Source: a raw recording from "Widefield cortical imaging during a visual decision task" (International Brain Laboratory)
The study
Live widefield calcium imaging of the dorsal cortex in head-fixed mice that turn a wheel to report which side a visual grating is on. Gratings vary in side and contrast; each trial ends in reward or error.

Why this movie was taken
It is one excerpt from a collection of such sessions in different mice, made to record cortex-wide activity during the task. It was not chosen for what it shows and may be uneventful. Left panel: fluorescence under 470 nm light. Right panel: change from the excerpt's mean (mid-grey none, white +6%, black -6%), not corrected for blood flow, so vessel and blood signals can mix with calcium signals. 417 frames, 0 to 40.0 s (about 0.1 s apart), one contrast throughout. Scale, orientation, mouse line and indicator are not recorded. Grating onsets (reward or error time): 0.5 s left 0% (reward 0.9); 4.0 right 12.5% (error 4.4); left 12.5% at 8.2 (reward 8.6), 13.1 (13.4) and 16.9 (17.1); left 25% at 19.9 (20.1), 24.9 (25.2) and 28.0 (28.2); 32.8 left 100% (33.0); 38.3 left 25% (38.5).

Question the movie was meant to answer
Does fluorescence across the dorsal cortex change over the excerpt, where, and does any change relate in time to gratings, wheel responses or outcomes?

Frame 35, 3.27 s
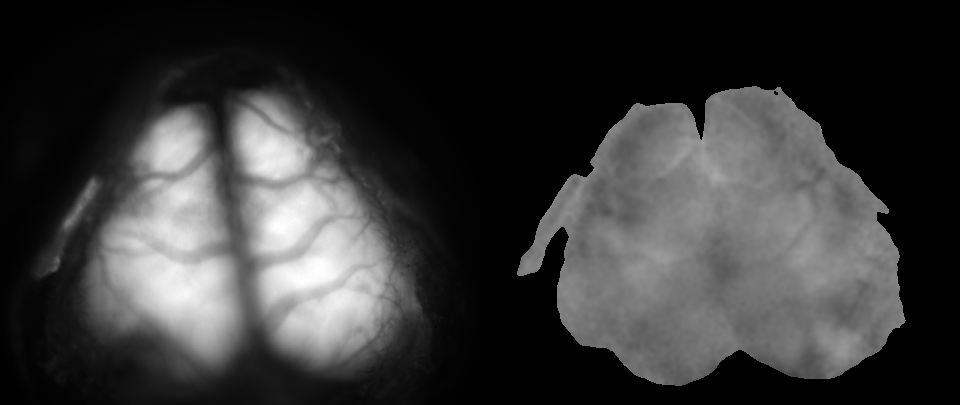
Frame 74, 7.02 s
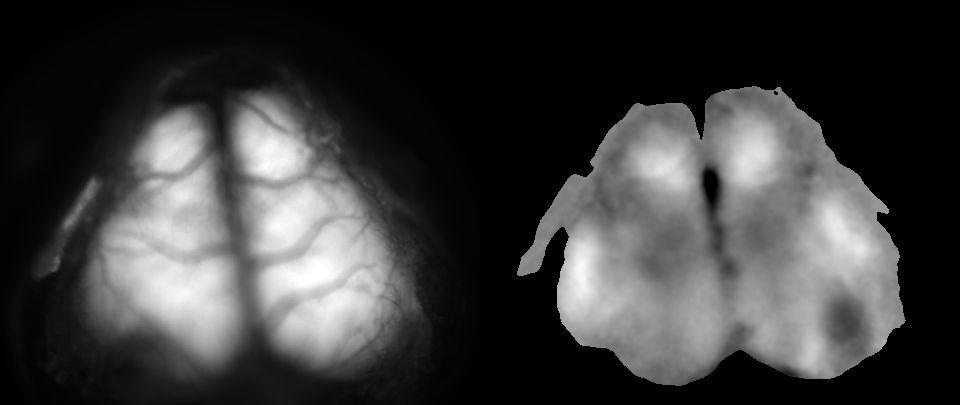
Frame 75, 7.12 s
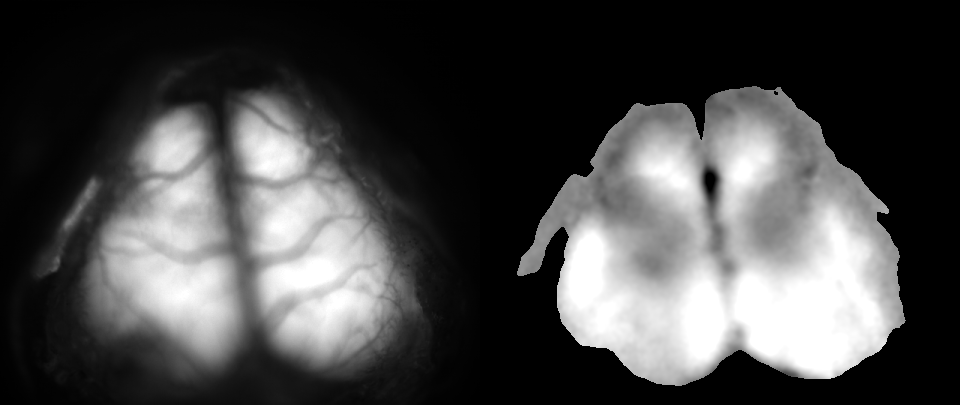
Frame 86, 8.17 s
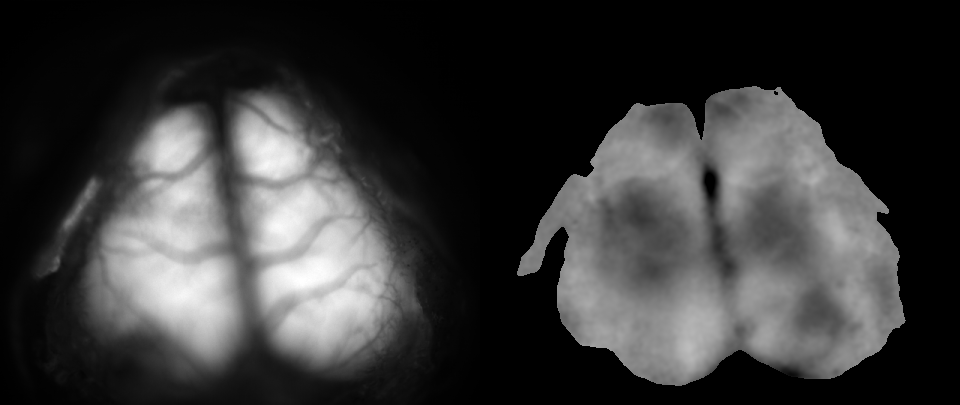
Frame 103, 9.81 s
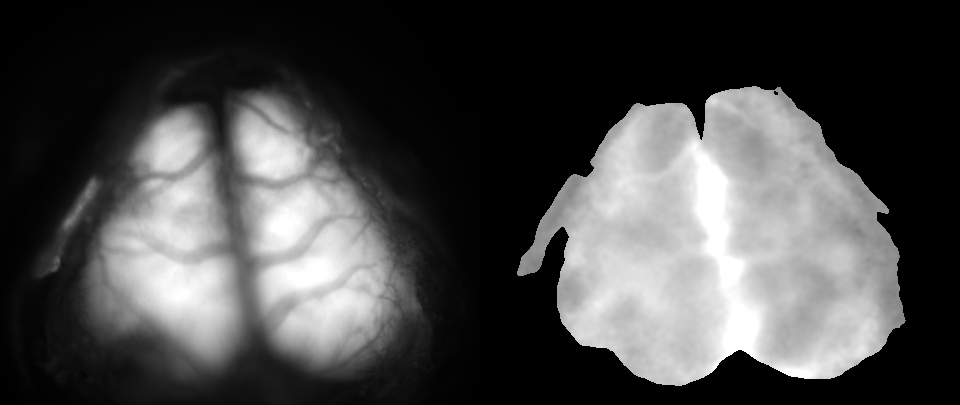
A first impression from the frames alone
A round visual-cortex site drops alone just before the posterior burst and is low again at other times. Seen: from 6.54 s a compact, sharply bounded spot falls well below its mean while its neighbours are raised. It is darkest around 6.83 s and is swept up to near the ceiling at 7.12 s. A similar low spot appears at about the same site at 8.17 and 17.12 s, and more weakly near 21.63 s. At 24.23 s the area is brighter than its surround. No matching spot is seen opposite. Inference: this could be a retinotopic patch or small higher visual area switching between suppression and release, perhaps through gaze or local inhibition. Its drop before the burst raises the possibility of rebound. A local vessel dilating is the main alternative.

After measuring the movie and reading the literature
A visual-cortex spot dims before a bright burst
Once, in one of four mouse recordings, a small round patch of what is probably visual cortex went dim for about half a second while its immediate surroundings did not, and then a bright burst covered the back of the cortex; the cause is untested, and five weaker dips at the same place were followed by a clear rise only twice.

What could not be tested comes first. There is no 405 nm channel, eye video, wheel trace or retinotopic map, and the event occurs once, in 1 of 4 movies. Its cause is therefore unknown.

What is seen is solid. In the raw 470 nm panel a round posterolateral site falls from 0.0% at 6.25 s to -4.6% at 6.92 s, while the ring around it stays within -1.0 to +1.5%. At 7.12 s the site jumps to +5.9%, reaching +12.4% by 7.31 s as both posterior hemispheres brighten. The contrast with the ring is -5.8%, against an ordinary spread of 1.05%. It is this movie's most extreme compact posterolateral drop. Subtraction of the excerpt mean, display clipping or blurring cannot make it, because the changes lie between successive raw frames.

The spot does not drop alone. The opposite posterolateral cortex falls by 2.7% as well, without a raised surround. Nor are dips here unusual: the site falls relative to its ring after grating onset in 9 of 10 trials, for three ring sizes (p 0.0007-0.012). The exception is the first trial, with 0% contrast, which rises. The site belongs to a bilateral posterolateral zone that fluctuates together outside the event, which I infer to be visual cortex.

A vessel fits poorly: recovery takes one 0.1 s frame and, by eye, the oval follows no vessel. Blood may still contribute to slower lows.

The dip starts within 0.1 s of the end of the 2 s interval that follows errors in this task (PMC8137147). That invites a grating-removal account, but none of 8 comparable moments in the other three mice gave an unusual drop. A gaze shift or blink is equally possible. Mouse V1 neurons can fall below baseline around saccades (PMC9534749), the nearest result that I opened.

Rebound came out against the claim. Of the 5 other dips, 2 were followed by a posterior rise of 2% or more, and without the event low contrast does not predict a rise (r = 0.05). Most posterior peaks had no such dip before them. That the burst is strongest within 7 px of the spot is a single coincidence that a high-gain site would also give.

Absence elsewhere is weaker than it looks. Planted holes were located in 177 of 180 trials, but would have ranked first reliably only in FD_36.

No match was found in the record, the passages read or ten searches. What is left is one well-measured local dimming of a known kind, with an untested cause.

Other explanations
1. Gaze shift, blink or grating removal changing input to part of the visual map (about 45%, a subtype of the leading explanation). For: round patch with raised surround; timing at 6.4 s. Against: no eye data; 0 of 8 error ends in other mice; grating side and hemisphere cannot be matched because orientation is not recorded.
2. Internally generated local inhibition without visual trigger (about 15%). For: occurs outside a trial. Against: no direct evidence.
3. Local inhibition with rebound, as the first reader proposed (about 8%). For: burst rise largest within 7 px of the spot; this site stays bright longest. Against: 2 of 5 other dips followed by a rise of 2% or more, r = 0.05; a generally high-gain site would look the same.
4. Blood flow or a local vessel (about 10%). For: 470 nm only, uncorrected; slower lows at 8.3-8.8 and 10.9 s may contain blood signal. Against: one-frame recovery, no vessel outline by eye.
5. Motion, focus or display (under 5%). Against: in the raw panel, smooth, no repeats.
6. Epileptiform GCaMP event, for the burst only (under 10%). For: +12%. Against: about 1 s long, posterior and asymmetric; reported events are brief, mostly anterolateral and symmetric (PMC5604087).

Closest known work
Nearest opened: PMC9534749 (passages). Same: brief suppression below baseline in mouse visual cortex, around saccades in the non-preferred direction. Differs: single units with known eye position. Left as new: one mesoscale round hole with raised surround before a burst, whose cause is unknown.
PMC5883328 (passages): widefield voltage imaging; arousal depolarises then hyperpolarises V1 and only hyperpolarises LM. Same: area-specific reduction in awake visual cortex. Differs: whole areas, slow.
PMC5604087 (passages): large brief GCaMP events; relevant to the burst only.
PMC8324299 (passages): widefield imaging in a wheel task; no focal drop in the passages returned.
PMC8137147 (passages): task timing; incorrect grating left partly off-screen, 2 s after errors.
PMC12408363 (passages): IBL study using widefield data.
Not opened: PMC12894671 (5-Hz bouts in visual and retrosplenial cortex, abstract); PMC3661981 (surround suppression and locomotion, abstract).

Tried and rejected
Rebound: not supported.
Error-end trigger: 1 of 1 here, 0 of 8 elsewhere.
Grating removal after reward: spot contrast falls in 8 of 8 testable offsets (-0.4 to -2.5, against -4.9 at the error end), but it usually falls from a peak that follows the outcome, so this is confounded.
Feedback: mixed sign, 6 rises and 4 falls.
Burst tied to displacement: r = 0.01, uninformative because the fixed mask may bias that registration to zero.
Geometric mirror site: contrast r = 0.07; it did not dip relative to its ring, but the reflection missed the opposite visual zone, so the left minimum was searched instead.
Detector nulls: planted holes show it cannot rank such an event first in FD_28 and FD_21.
A last literature search was refused at the limit.

